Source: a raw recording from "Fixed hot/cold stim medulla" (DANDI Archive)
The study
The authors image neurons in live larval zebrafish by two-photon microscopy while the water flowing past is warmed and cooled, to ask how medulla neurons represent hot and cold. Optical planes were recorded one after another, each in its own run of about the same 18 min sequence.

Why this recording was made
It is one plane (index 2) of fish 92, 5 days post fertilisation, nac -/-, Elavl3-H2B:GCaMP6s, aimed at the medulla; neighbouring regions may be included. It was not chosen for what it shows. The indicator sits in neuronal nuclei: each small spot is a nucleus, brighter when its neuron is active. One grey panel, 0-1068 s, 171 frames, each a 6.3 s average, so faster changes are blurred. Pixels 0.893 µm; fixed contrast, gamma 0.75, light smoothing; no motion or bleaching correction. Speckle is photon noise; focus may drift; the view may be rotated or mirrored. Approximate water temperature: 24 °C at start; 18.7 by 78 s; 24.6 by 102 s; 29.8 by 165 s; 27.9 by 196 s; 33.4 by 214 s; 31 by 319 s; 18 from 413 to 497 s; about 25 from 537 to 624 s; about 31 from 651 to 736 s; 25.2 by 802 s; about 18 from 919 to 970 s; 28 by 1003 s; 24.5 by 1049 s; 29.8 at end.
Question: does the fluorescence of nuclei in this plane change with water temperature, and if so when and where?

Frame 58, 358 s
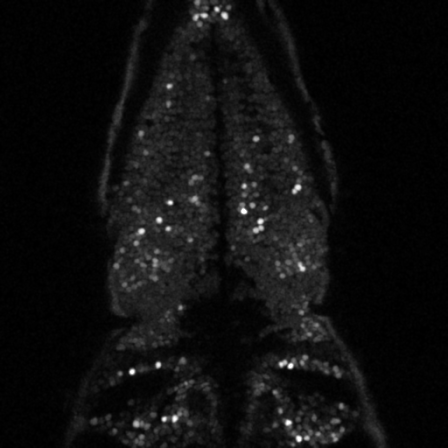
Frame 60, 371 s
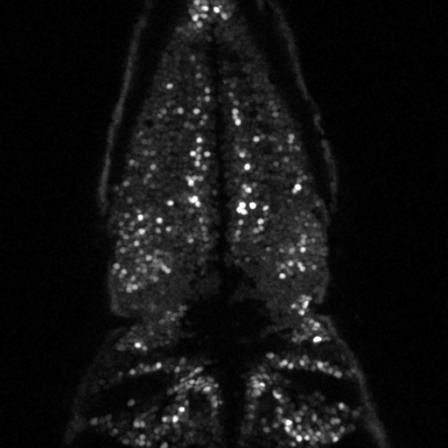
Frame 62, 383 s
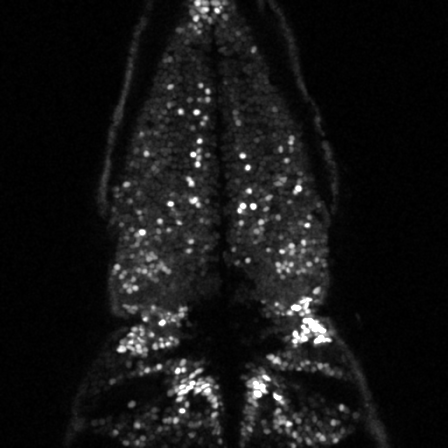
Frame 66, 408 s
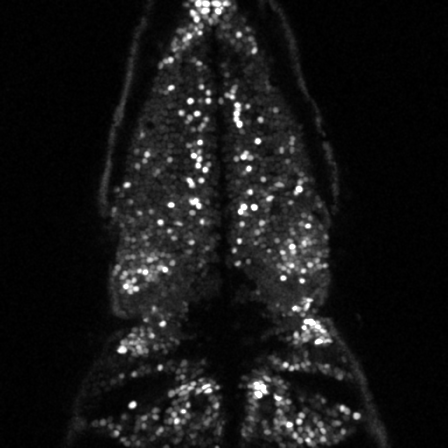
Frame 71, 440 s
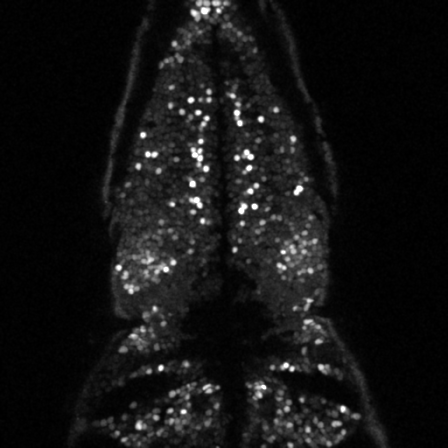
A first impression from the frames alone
Cooling out of long heat sets off a dense surge in two separated groups, while the row between them barely changes. Seen: from 377 to 396 s the broad-edge groups and the arcs become the brightest tissue in the plane, packed with active nuclei, then decay through 427-452 s although the water is still getting colder or is held cold. A weaker version follows the next long heat (773-792 s). The coolings that start near 24 °C (first and third cold) do not recruit the edge groups. Inference: the groups may carry relief from heat, or a swimming state it evokes. The dense, tightly packed nuclei suggest cerebellar granule cells in two territories, with the row perhaps Purkinje or other output cells that are not driven in proportion. Temperature level or cooling rate alone does not explain a response that depends on where cooling began.

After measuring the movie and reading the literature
Cell clusters fire as long heat ends
In one young zebrafish, two matching clusters of cells, probably at the outer rim of the cerebellum, lit up in all four coolings from about 31 °C seen in two recordings (weakly in one) and in none of the four coolings from about 24 °C, but whether earlier heat, the temperature range crossed, or swimming causes this was not tested.

What the claim most needs could not be tested here: equal coolings after short and long heat, a tail record, cell identity, and a second fish.

What is seen is clear for one of the two groups named. During the long cooling from 31 to 18 °C, paired groups at the lateral rim of the probable cerebellum rose four- to sixfold over baseline, peaked near 383-390 s, and faded before and during the 18 °C hold. They lie rostral to the medulla's broad lateral groups, which respond to ordinary cold. In the main plane 38 of 45 nuclei responded in the first cooling out of heat and 16 of 45 in the second, against three of 45 in each cooling from about 24 °C. In plane 1 of the same fish, a separate run, the counts were 24 and 26 of 42, against six and none. So the groups responded in four of four heat exits and none of four coolings from 24 °C. One of the four was weak: the main plane's second response reached only 4 MAD, and its left side alone was not significant.

Focus-matched frames show the same tissue dim. A medulla-wide burst at 144-151 s left the groups silent, and image movement during the responses was ordinary. Averaging blurs timing but cannot produce selectivity between coolings.

The first reading needs three corrections. The arcs also answer coolings from 24 °C, strongly in plane 1. The row does rise, to about 1.5, though it fluctuates throughout. The second response is weaker only in the main plane; in plane 1 it is larger.

Cause remains open. Neither temperature level nor cooling rate alone fits the edge groups. Memory of long heat fits, but so does tuning to falling temperature through about 28-22 °C, because coolings from 24 °C miss the top of that range. I first took a silent 32 s cooling from 28.3 to 24.5 °C to favour memory. Measured at the same elapsed time, two of the four real heat exits had also barely risen (0.16 and -0.10), so that test decides nothing. Ordinary swims evoked by leaving heat also remain possible. Relief is untested. Granule and Purkinje identities are inferred from position and packing.

The claim extends to these edge groups in two planes of one fish. Deeper planes and fish 91 miss the groups, and fish 90's focus swings too far. The record reports no results. The nearest paper opened, PMC11255392, shows larval granule cells coding light transitions, with intermediate preferences and delayed ramps. What is left as new is the contrast between cooling from sustained warmth and cooling from 24 °C.

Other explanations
1. Tuning to falling temperature in a band of about 28-22 °C. For: coolings from 24 °C miss its upper part; half-rises fell at 23.0-28.3 °C. Against: only the short 28.3 to 24.5 °C cooling, uninformative in half the comparisons. About 0.35.

2. A swim or posture state evoked by leaving heat. For: onset is late and variable (peaks 773 against 798-817 s), no tail record, 6.3 s averaging hides bouts. Against: the 144-151 s medulla burst left the edge regions at 0.03-0.06; the edge mean rose at most 0.24 (main) and 0.45 (plane 1) after the largest frame-to-frame changes; image change during responses was ordinary (31st-53rd percentile). These bear on gross movement, not ordinary swims. About 0.3.

3. Simple cold or cooling-rate response. Edge groups: under 0.03. Arcs: a cold component is shown.

4. Focus shift, movement or display. Focus-matched frames 128-133 (structure correlation 0.96-0.97) read 13-16 against 49-71. Under 0.03.

5. Relief or valence: nothing here tests it. About 0.05.

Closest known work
PMC11255392 (passages opened), nearest: larval zebrafish granule cells under changing light. Same: granule cells code stimulus transitions, some prefer intermediate levels, some are suppressed for seconds and then ramp up. Differs: light, not temperature. What is left as new: a bilateral group answering cooling from sustained warmth but not cooling from 24 °C.

PMC8456632 (passages opened): larval swimming at steady 18-33 °C, with a check on whether the preceding recording was warmer or colder. Behaviour only.

PMC5605521 (abstract only): granule cells and recovery from conditioned fear. PMC6589718 (abstract only): human perception of falling noxious heat; a conceptual parallel only.

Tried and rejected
Averaging, display and excerpting: 6.3 s averaging and the slow nuclear indicator blur onset and lengthen decay but cannot create a response in some coolings and not others. Clipping (up to 465 pixels at frame 63) lowers the peak. The whole run was used, with one fixed contrast. Regions were drawn around the surge in the main movie, which inflates its size there; the same boxes on plane 1 and cross-selection of nuclei reduce this concern.

A nucleus search in planes 10 and 13 and fish 90 and 91 found scattered cells selective for the long cooling (31, 12, 16, 10), few of which responded at the second exit in planes 10, 13 and fish 91 (3, 1, 5); fish 90's 15 cannot be trusted. None counts as a repeat.

The short cooling as proof of heat memory was tested and withdrawn. Plane 1's edge groups and arcs begin raised at 0 s; this could be the previous run's warm end or scan onset and was not used.

